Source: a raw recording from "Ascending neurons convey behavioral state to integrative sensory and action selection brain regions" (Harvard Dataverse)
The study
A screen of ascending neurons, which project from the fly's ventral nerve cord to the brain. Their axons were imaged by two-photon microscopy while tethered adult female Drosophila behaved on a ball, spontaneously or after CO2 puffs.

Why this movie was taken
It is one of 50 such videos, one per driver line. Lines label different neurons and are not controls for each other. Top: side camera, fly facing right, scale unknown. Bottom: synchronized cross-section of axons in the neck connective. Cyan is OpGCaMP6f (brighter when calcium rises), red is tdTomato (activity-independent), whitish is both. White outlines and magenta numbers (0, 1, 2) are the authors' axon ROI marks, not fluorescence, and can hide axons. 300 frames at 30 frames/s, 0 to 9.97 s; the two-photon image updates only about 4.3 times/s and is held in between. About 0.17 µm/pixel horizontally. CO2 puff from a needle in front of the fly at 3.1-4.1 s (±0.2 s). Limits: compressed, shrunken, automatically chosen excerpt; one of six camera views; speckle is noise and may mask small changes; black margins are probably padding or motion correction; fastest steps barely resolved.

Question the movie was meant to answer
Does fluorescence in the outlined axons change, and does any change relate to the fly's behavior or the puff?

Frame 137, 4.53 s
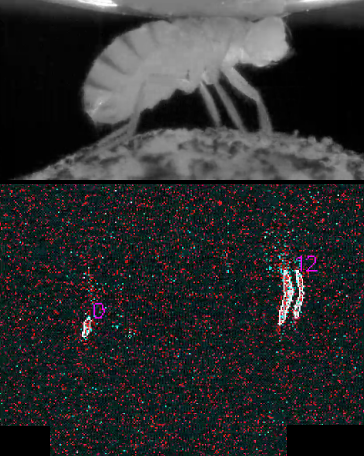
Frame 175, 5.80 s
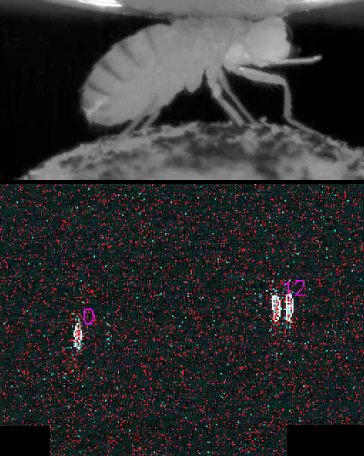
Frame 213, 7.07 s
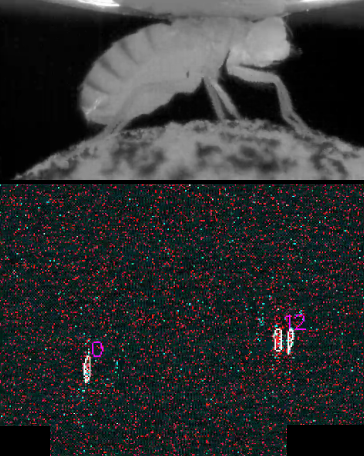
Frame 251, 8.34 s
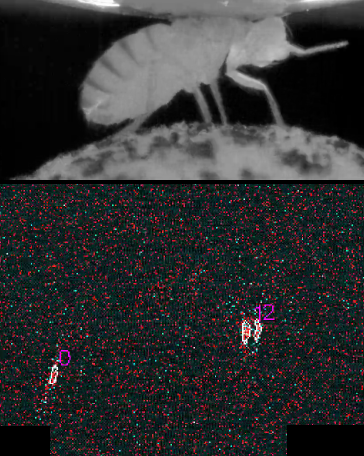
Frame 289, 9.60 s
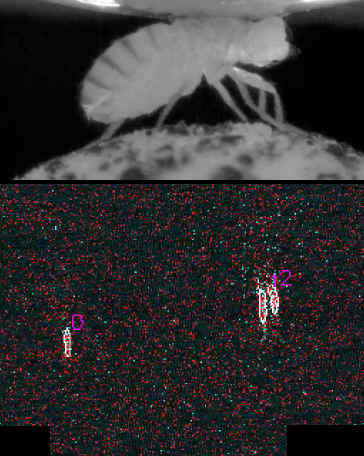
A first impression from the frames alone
Unoutlined OpGCaMP6f groups travel with the axons during movement and could be a left-right pair of extra axons. Seen: a group of OpGCaMP6f specks without added tdTomato recurs medial to axon 0 (about 4.27, 5.10, 5.67, 5.97, 6.24, 7.07, 9.10 s) at nearly constant spacing while the connective moves. A second group recurs medial and above the pair (about 4.27, 5.10, 7.07, 7.67, 8.80, 9.10 s). The first lies about as far inward from axon 0 as the second lies from axon 2, roughly 5-6 micrometres. Inference: these could be bilateral homologues with little tdTomato and low resting calcium, visible only when active and therefore missed by outlines that depend on tdTomato. The second group sits higher relative to its axons than the first, so the symmetry is imperfect. Autofluorescent tissue moved into the plane is the main alternative.

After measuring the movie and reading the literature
Two unmarked axon-like signals brighten during movement
In one recording of one fly, two thin spots that nobody outlined, one on each side of the neck nerve cord, light up in the calcium channel once the fly moves and travel with the marked axons, so they are probably extra nerve fibres carrying little of the red marker.

What could not be tested comes first. There was no second fly of this line, no recording without the calcium indicator, no raw data and no anatomical axon count. What follows concerns two profiles in one movement bout of one fly.

Three axons are outlined in this fly's neck connective: axon 0 on the left of the image, and a close pair on the right. The first reader saw loose cyan specks beside them during movement and asked whether they were more axons.

The specks are real. After alignment on the outlines, with all marks hidden, they average into two upright profiles, one medial to axon 0, one medial to and above the pair. They pass a strict control in 20 and 22 of 25 moving images, against 1 and 0 of 14 resting ones. Positions found in half of the moving images hold in the other half, and scrambling the alignment largely destroys them. Averaging or compression did not make them. The left one has no detectable red; the right one has little, with a hint that may be spill from its neighbour.

Two results favour calcium over tissue sliding into view. Both places hold a faint signal at rest, above all 60 and all 55 equally searched controls, though only just on the left. Both are also brighter than at rest when the moving connective lies near its resting position. Weakly expressing extra axons are thus the best account, at about 65%.

Several measurements go against it. The right profile brightens with displacement. A midline spot vanishes as the fly moves, so the section does change. Fluctuations during movement lack the slow course of calcium and follow neither ball nor leg motion convincingly. Puff and movement start together.

Pairing is weaker, at about 45%. The profiles share a midpoint with axons 0 and 2 and covary modestly even after displacement is regressed out, but the right one rides too high, and motion out of the section could drive both.

None of four other lines shows a clear cyan-only pair, although the same method would have found one this bright. They label other cells, so this argues only against a fixed autofluorescent landmark.

The nearest paper opened is the source itself. Its passages admit weak expression and missed axons, and show that outlining uses both colours, with one optional frame-selection step on tdTomato alone. What remains new is small: a probable undercount of axons in one excerpt, useful to those reusing these data.

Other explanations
1. Autofluorescent or other tissue brought into the section, about 22%. For: movement onset; little red, so no red motion control; B tracks displacement; an unoutlined red-and-cyan spot near x 203 at rest (12.9 and 9.6 SD) is absent from the moving average and not recovered at five motion fractions, so the section changes. Against: faint signal at both places at rest (0 of 60 and 0 of 55 controls as high), raised signal near resting position, axon-like shape, no clear equivalent pair in four other lines. Motion along the body axis was not measurable.
2. Noise, overlay, compression, averaging or excerpting, under 2%: see held-out halves, off-target windows and scrambled registration; the specks are also visible in unaveraged frames. The excerpt was chosen from the authors' traces of the outlined axons, so it favours active periods and limits generality.
3. Ghost or blur of outlined axons, about 3%: these are strongly red; offsets differ in sign and height. Spill from axon 1 may add a little at B.
4. Real processes other than this line's ascending axons (glia, trachea wall, descending or sensory fibres, leaky expression), about 8%: not separable here.
5. Puff rather than movement as trigger: unresolved, both start at 3.1-3.3 s in one trial. Signal persists to 9.8 s, almost 6 s after the puff, which fits movement better (inference).

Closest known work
Nearest opened: PMC10076225 (by passages). Same recording and method, general limits as above; what is left as new is only the description of two specific unoutlined profiles in this SS49172 excerpt.
PMC6197219 (opened by passages): same lab, coronal connective imaging with GCaMP6s and tdTomato; left and right MDNs correlated at r 0.93; co-labelled outlined axons, whereas A and B have little red and r about 0.4.
PMC9411199 (opened by passages): same lab, pan-neuronal GCaMP6f and tdTomato in the connective; not this line.
PMC11759409 (opened by passages): split-GAL4 resource; no SS49172 passage returned; lists a 52-line ascending set (Minegishi 2023) that may hold the anatomy.
PMC9518861 (abstract only, not opened): motion artefacts corrected with a co-expressed red protein, the control A and B lack.
PMC12214772 (abstract only, not opened): moving autofluorescent or scattering tissue alters collected light; supports rival 1.
PMC12222017 (abstract only, not opened): connectome of ascending and descending neurons; not matched to this line.

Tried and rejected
Behaviour tuning: per-image noise 1.7 and weak correlations within movement, so none is claimed. Slow calcium dynamics: near-zero autocorrelation, not shown. A later onset of A than B: images 14-17 give A -0.3, 0.3, 1.6, 4.5 and B 6.5, 3.0, 13.7, 6.5, but images 16-17 are distorted and n is one bout; not claimed, though unequal onsets would count against a synchronous pair. Recovering the midline spot during movement failed. Earlier rest tests compared a best-fit position with unsearched controls (A 2.7 against a maximum of 2.83); replaced by the search-matched test in a check. A broad-window null in SS41806 was too wide to find axons plainly visible there (4.5 and 5.6 below its 95th percentile of 9.4), so that negative does not count. Not every near-resting moving image was bright: A 1.9 and 2.2, B -0.5 and 1.6 at the lowest.

